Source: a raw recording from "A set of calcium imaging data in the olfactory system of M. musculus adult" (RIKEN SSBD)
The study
In vivo two-photon GCaMP imaging of the adult mouse olfactory system (sensory neuron cell bodies, their axon terminals in glomeruli, mitral/tufted cells), comparing activity during nasal airflow and during odors at several dilutions.

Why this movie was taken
It is one trial of many, here with increased nasal airflow (rates unknown); another trial in the record used amyl acetate. The field is olfactory bulb glomeruli; the label in mitral/tufted dendrites is inferred, the GCaMP variant and genotype unrecorded. Artificial sniffing, one cycle per 0.6 s, is inferred. Both panels show the same 509 x 24 µm strip, 0.66 µm per pixel. Top: fluorescence in gray, lightly smoothed. Bottom: dF/F against the 36-41 s mean, 4 µm blur; black no change, red +30%, yellow +80%, white +150% or more, blue -25%, cyan -50%. There are 264 frames, 0.106 s apart, each the mean of 3 scans, covering 36.0-63.9 s of a 70 s recording. Stimulus times are unrecorded; onset near 43 s is inferred from sampled trials, offset unknown. No motion or bleaching correction, so tissue shifts can mimic signal changes. The trial was not selected for its content and may be uneventful.

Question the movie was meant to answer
Does fluorescence along this strip change when nasal airflow is increased, and if so where, when and in which direction?

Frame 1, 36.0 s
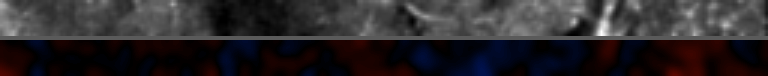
Mitral and tufted cells are the output neurons of the olfactory bulb, and this strip probably crosses the glomeruli where their apical dendrites branch into tufts. Each glomerulus gathers axons from sensory neurons that express the same odorant receptor. These axons release glutamate onto the tufts, while periglomerular and short-axon cells provide inhibition. Calcium entering active dendrites brightens GCaMP, so a rise reports excitation and a fall suggests that ongoing activity has been suppressed.

Other work shows that many sensory neurons respond to the mechanical force of airflow as well as to odor [PMC12506969]. Stronger flow could therefore excite some glomeruli, and lateral inhibition could quiet others. This trial tests which happens here.

For now the circuit appears to be at its pre-stimulus baseline, probably still receiving rhythmic input from the inferred artificial sniffing. Resting GCaMP fluorescence reveals finely textured neuropil, interrupted by a dark gap that may be a vessel, unlabeled tissue or simply a stretch where labeled dendrites are sparse or out of focus. A thin, curved bright process and a brighter oblique one are probably dendrites. Departures from baseline are weak, patchy and of both signs, with no glomerulus-sized domain strongly active. They could reflect spontaneous or sniff-locked activity, noise, or slight tissue movement, which one frame cannot separate.

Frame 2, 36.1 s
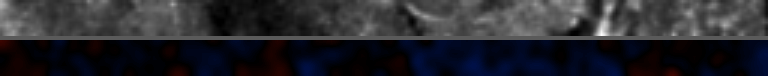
The circuit is still at its pre-stimulus baseline, and nothing here counts as a glomerular response. The slight elevation in the neuropil beyond the oblique process has gone within 0.1 s, and the process itself has slipped from about 2% above its mean to 2% below. Nearly every part of both falls together, so photon noise alone explains this poorly. Dendritic calcium could clear this fast, since GCaMP6f decays in about 150 ms in cortical neurons in vivo [PMC7378796], although the variant used here is unknown. A tiny focus change could also dim both.

The neuropil between the curved and oblique processes is slightly below its baseline mean in both frames. That shared dip could be a trough between sniff-driven inputs, since one frame covers about a sixth of the inferred 0.6 s cycle. It is too weak and brief to call inhibition, and only its return at a regular interval would support sniff locking.

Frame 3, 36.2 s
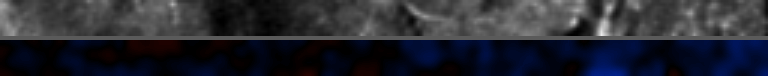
The glomerular circuit is still at rest, with no sign that any group of mitral or tufted dendrites has been excited or clearly inhibited. The slight dip below baseline now extends past the oblique process into neuropil that was near its mean 0.1 s ago. Between the two processes, where the dip was already present, it has become patchier.

The deepest part lies along the oblique process, about 7% below its mean. The tissue has not moved measurably sideways, but a small change of focus would dim such a bright, narrow structure without any change in calcium, so movement in depth is a candidate there. The broader, fainter dip, which nearly all of the far neuropil shares, could be the falling phase of calcium after an earlier sniff-driven input, as the circuit waits for the next one. It could also be a small focus change, though neuropil on the other side of the dark gap shows a weak patch of the opposite sign. Only a repeat at about 0.6 s intervals would favor sniff locking.

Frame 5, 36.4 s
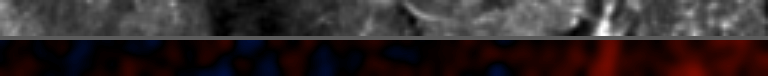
Mitral and tufted dendrites beyond the oblique process may be receiving a weak pre-stimulus input. Their neuropil has gone from slightly below baseline to modestly above it in about 0.2 s, passing close to baseline on the way. The rise is clearest along the oblique process, which turned positive first, and in the neuropil beyond it. It fades toward the curved process, while tissue on the other side of the dark gap stays a weak mixture of both signs.

A calcium rise this fast is plausible for GCaMP when glutamate from sensory axons depolarizes the tufts, so this could be the upstroke of a sniff-driven input. Still, the oblique process showed the deepest dip and now shows one of the strongest rises, as a small shift or focus change would produce. The resting image shows no obvious displacement, but that does not exclude movement in depth. One reversal cannot establish a 0.6 s rhythm, and it precedes the inferred airflow increase by several seconds.

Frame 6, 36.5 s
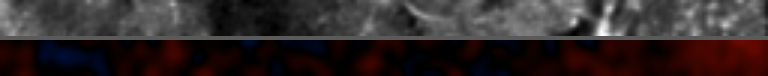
The neuropil beyond the oblique process may still hold a weak calcium elevation of about 8%, while the process itself is already falling from its peak. The process has lost more than half of its rise in 0.1 s, yet the neuropil toward the far end of the strip stays modestly raised, more evenly than before. A fast GCaMP could almost keep up with such a fall, so calcium clearance in a dendrite is possible. A small change of focus fits equally well, because the process has now dipped, risen and begun to fall again while nothing has moved measurably sideways.

The far neuropil has now stayed raised for two frames, as a decaying sniff-driven input would, though a lasting focus change could do the same. Elsewhere, weak patches of both signs continue to rearrange, including a new dip on the other side of the dark gap. No glomerulus is clearly recruited or suppressed. The dip and rise may be one cycle of resting, sniff-timed input, which only its repetition could show.

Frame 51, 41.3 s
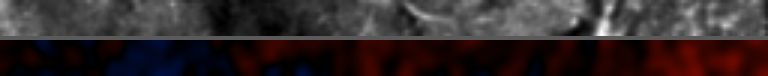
The circuit is still in its pre-stimulus state, but the neuropil beyond the oblique process is rhythmically modulated rather than simply noisy. Its signal has kept swinging about 6% either side of baseline every 0.6 s, matching the inferred sniff cycle. In the latest cycle it slips below baseline by 40.9 s, is lowest, near -8%, at 41.0 s, and is raised to about +8% at 41.2-41.3 s.

Sniff-timed glutamate release from sensory axons could produce this, with calcium rising in the tufts and partly clearing between inputs. Regional timing supports that. Neuropil between the two processes swings only about 2% and runs nearly 0.1 s ahead, and tissue across the dark gap swings weakly and later, as glomeruli with different sniff phases might. Breathing or pulse could also move tissue through focus on a regular schedule. The oblique process swings most, about 8% either way, so movement in depth remains possible, although sideways displacement is negligible. No glomerulus has gained sustained excitation or suppression since 36.5 s.

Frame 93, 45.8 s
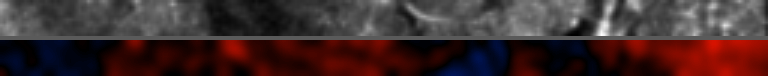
Stronger airflow is now probably exciting at least two glomerulus-sized groups of mitral and tufted dendrites. At 43.5 s calcium rises abruptly in the neuropil beyond the oblique process, reaching about +50% within 0.2-0.3 s and peaking near +57% at 44.3 s. Neuropil before the curved process follows within about 0.1 s and reaches +35% at 43.9 s. Its rise extends by about 20% into the dark gap, so labeled dendrites probably run there too and the gap is not simply a vessel. Glutamate from flow-activated sensory axons would explain this, and the timing fits the inferred onset near 43 s.

Neuropil between the processes jumps to about +17% with the first input but then falls back to swings of roughly 0 to +7%. That brief rise could be weak excitation or a small shift in depth at onset. Tissue across the gap gains only a few percent. These regional borders and the stable texture argue against a uniform focus change.

The strong responses already weaken from cycle to cycle. Beyond the oblique process the peaks fall from +57% to +46% and then +34% by 45.5 s, with calcium still about 18% above baseline at 45.8 s; before the curved process they halve to about +16%. Adaptation is common in sensory glutamate drive onto these dendrites during odors [PMC8059884] and is plausible here. No region shows sustained suppression.

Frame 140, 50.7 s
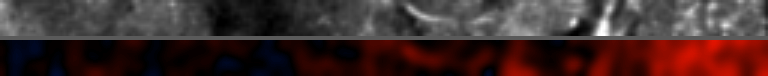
Mitral and tufted dendrites beyond the oblique process are still excited by the airflow, but the response has sagged and is only now picking up. Their calcium peaks fall from about +31% at 46.7 s to +17% at 49.2 s, with troughs close to baseline by 50.0 s, and then recover to about +23% at 50.3 s. Neuropil before the curved process fades in parallel, from about +14% to +5-9% at its peaks. A decline shared by two separate regions points to sensory adaptation or a change in the airflow, while the partial recovery is hard to explain by bleaching.

The swing itself is probably not purely calcium. The far neuropil now swings by about 18 percentage points per cycle, against about 12 before stimulation, so part of the sniff-timed input may have grown. But the oblique process swings by about 16 points in both periods, whether or not its neighbors are excited, which suggests a steady contribution from movement in depth. The persistent elevation is therefore firmer evidence of excitation.

Neuropil between the processes is near baseline apart from a narrow central patch, raised by about 5-7%. The bright patch at the gap's edge, which rose with the response, has faded. The far side of the gap remains mixed, and no region shows sustained suppression.

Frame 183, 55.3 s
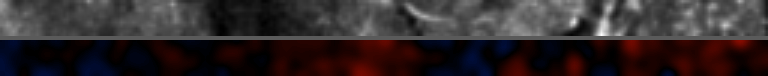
Mitral and tufted dendrites beyond the oblique process have held a steady, partly recovered response through most of this interval, and it may now be ending. Each sniff cycle lifts their calcium to about +24-30%, as high as +30% at 53.9 s, and the cycle average stays near +17% until about 54.6 s. The next peak, at 55.0 s, reaches only +18%, and the signal is down to about +5% by 55.3 s. Such a plateau suggests that sensory input had stopped adapting, and the late fall that airflow may be returning to normal.

Neuropil before the curved process keeps a smaller plateau of about +5-7%, with peaks near +10%. Its peaks come on average about 0.1 s after those in the far neuropil, as at 55.2 s, which fits glomeruli receiving sniff-driven input at different phases and is not what one shared movement would give. The abrupt shared rise of both processes and the far neuropil at 55.0 s still suggests some movement in depth.

Tissue across the gap averages within about 2% of baseline, so bleaching has been slight, and no region shows sustained suppression. The narrow patch between the processes remains raised by about 7-9%.

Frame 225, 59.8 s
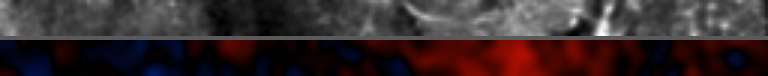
The dendrites beyond the oblique process have lost their airflow-related excitation. Their last weak peak, about +8%, comes at 55.7 s, and from then on calcium only swings around a level slightly below baseline, as low as -11% at 57.7 s and about -6% at 59.6 s. The rise before the curved process has also gone by about 56 s. Both regions ending together suggests that the airflow has returned to normal. The oblique process also dips, to about -14% at 56.6 and 57.2 s, before recovering, so the slight undershoot could be a small shift in depth as well as reduced input. It is too shallow to establish suppression.

Neuropil between the two processes now behaves differently. Apart from its narrow, already raised central patch, it is near baseline until about 58.5 s. From about 59 s it brightens, reaching +9% at 59.2 s and +12% at 59.8 s, or almost +20% in the patch. The rise begins sharply at the curved process and spreads across the neuropil as one domain, and at 59.7 s it is present while the far neuropil is still low, so a uniform focus change or noise is a poor explanation. Its dendrites may be receiving a late input or recovering from inhibition, but no clear suppression preceded this, and slow, uneven tissue drift remains possible. Across the gap, weak changes of both signs still show no sustained response.

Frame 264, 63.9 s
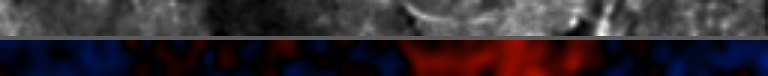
Dendrites between the curved and oblique processes hold the late rise seen at 59.8 s. Averaged over each inferred sniff cycle, they stay about 6-9% above baseline; in the last cycle they swing from about +9% to +4% and back to +11%, with the narrow central patch reaching +16%. The rise keeps its sharp border at the curved process, as excitation confined to one glomerulus would. Mitral or tufted dendrites there may be getting late or rebound excitation, but slow drift in depth could also cause a lasting rise this late, especially in the patch.

Beyond the oblique process, the neuropil keeps its resting rhythm around a level about 2% below baseline. It drops to about -10% at 63.8 s, then partly recovers. Troughs of 8-11% were seen both before the stimulus and after the response, so this one needs no local inhibition. Bleaching adds little, because tissue across the gap still averages within about 2% of baseline.

Overall, the best evidence for an airflow response is the paired rise beyond the oblique process and before the curved process. Both began at 43.5-43.6 s, were strongest at 43.8-44.4 s, sagged, partly recovered and were lost at about 55.5-56 s. With no stimulus times and only one trial, that link remains probable, and no suppression is established.

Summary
Sensory axons expressing one receptor converge on a glomerulus and release glutamate onto mitral and tufted dendrites, whose calcium entry brightens GCaMP, while local interneurons restrain the circuit. Before about 43.5 s, fluorescence only swung around baseline every 0.6 s, most strongly beyond and along the oblique process, which supports the inferred sniff cycle.

At 43.5 s calcium rose abruptly in two regions. Beyond the oblique process it reached about +50% within 0.2-0.3 s and peaked near +57% at 44.3 s. Before the curved process, extending into the dark gap, it peaked near +35% at 43.9 s. Neuropil between the processes jumped to about +17% and fell back; tissue across the gap gained only a few percent. Both main responses weakened over the next two seconds, sagged to their lowest near 49-50 s, partly recovered from about 50.3 s and held until about 54.6 s. Both were lost by about 56 s.

Between the processes, a separate, smaller rise began near 59 s and lasted to 63.9 s.

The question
Yes, probably. Fluorescence increases from about 43.5 s to 55.5 s beyond the oblique process and, more weakly, between the dark gap and the curved process, with the largest rises at 43.8-44.4 s. Tissue across the gap hardly responds. The sudden onset, regional borders and joint return favor an airflow response. In the amyl acetate trial of the same strip, responses fill nearly the same time window but different places: strongly between the processes and at the far end across the gap, with almost none beyond the oblique process. That selectivity makes a shared focus shift an unlikely cause of the main rises. Still, stimulus times are unrecorded, and this is one airflow trial without motion correction. No airflow-linked suppression is established: the shallow dips after 56 s are close to the resting swing, and bleaching is slight.

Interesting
1. The response peaks, sags and partly recovers in both regions. Sensory adaptation could reduce input before it rebounds, or the airflow itself may vary. Presynaptic inhibition is possible, although in other work it contributed little to the time course of sensory terminal calcium across inhalations [PMC8059884]. I am confident of the time course, not of its cause. Recording airflow while imaging axon terminals and dendrites, with and without GABA-B blockade, would test this.

2. The 0.6 s modulation persists before, during and after the response, on top of sustained calcium. Its timing differs by up to about 0.1 s between regions and it grows beyond the oblique process during the response, as sniff-timed glutamate release would predict. The oblique process, however, swings by much the same amount throughout this trial and the odor trial, so movement in depth probably contributes there. Aligning the signal to recorded sniffs, with a calcium-insensitive reference fluorophore and a pause in sniffing, would separate these.

3. Dendrites between the processes brighten several seconds after the main response ends. The rise fills much of the domain that amyl acetate excites, so it may belong to one glomerulus receiving late input or rebounding from inhibition. The odor trial shows no such late rise; there this domain dips slightly below baseline. Confidence is low because slow focal drift is possible. Repeated trials, blank trials and volumetric imaging would show whether it follows airflow offset.

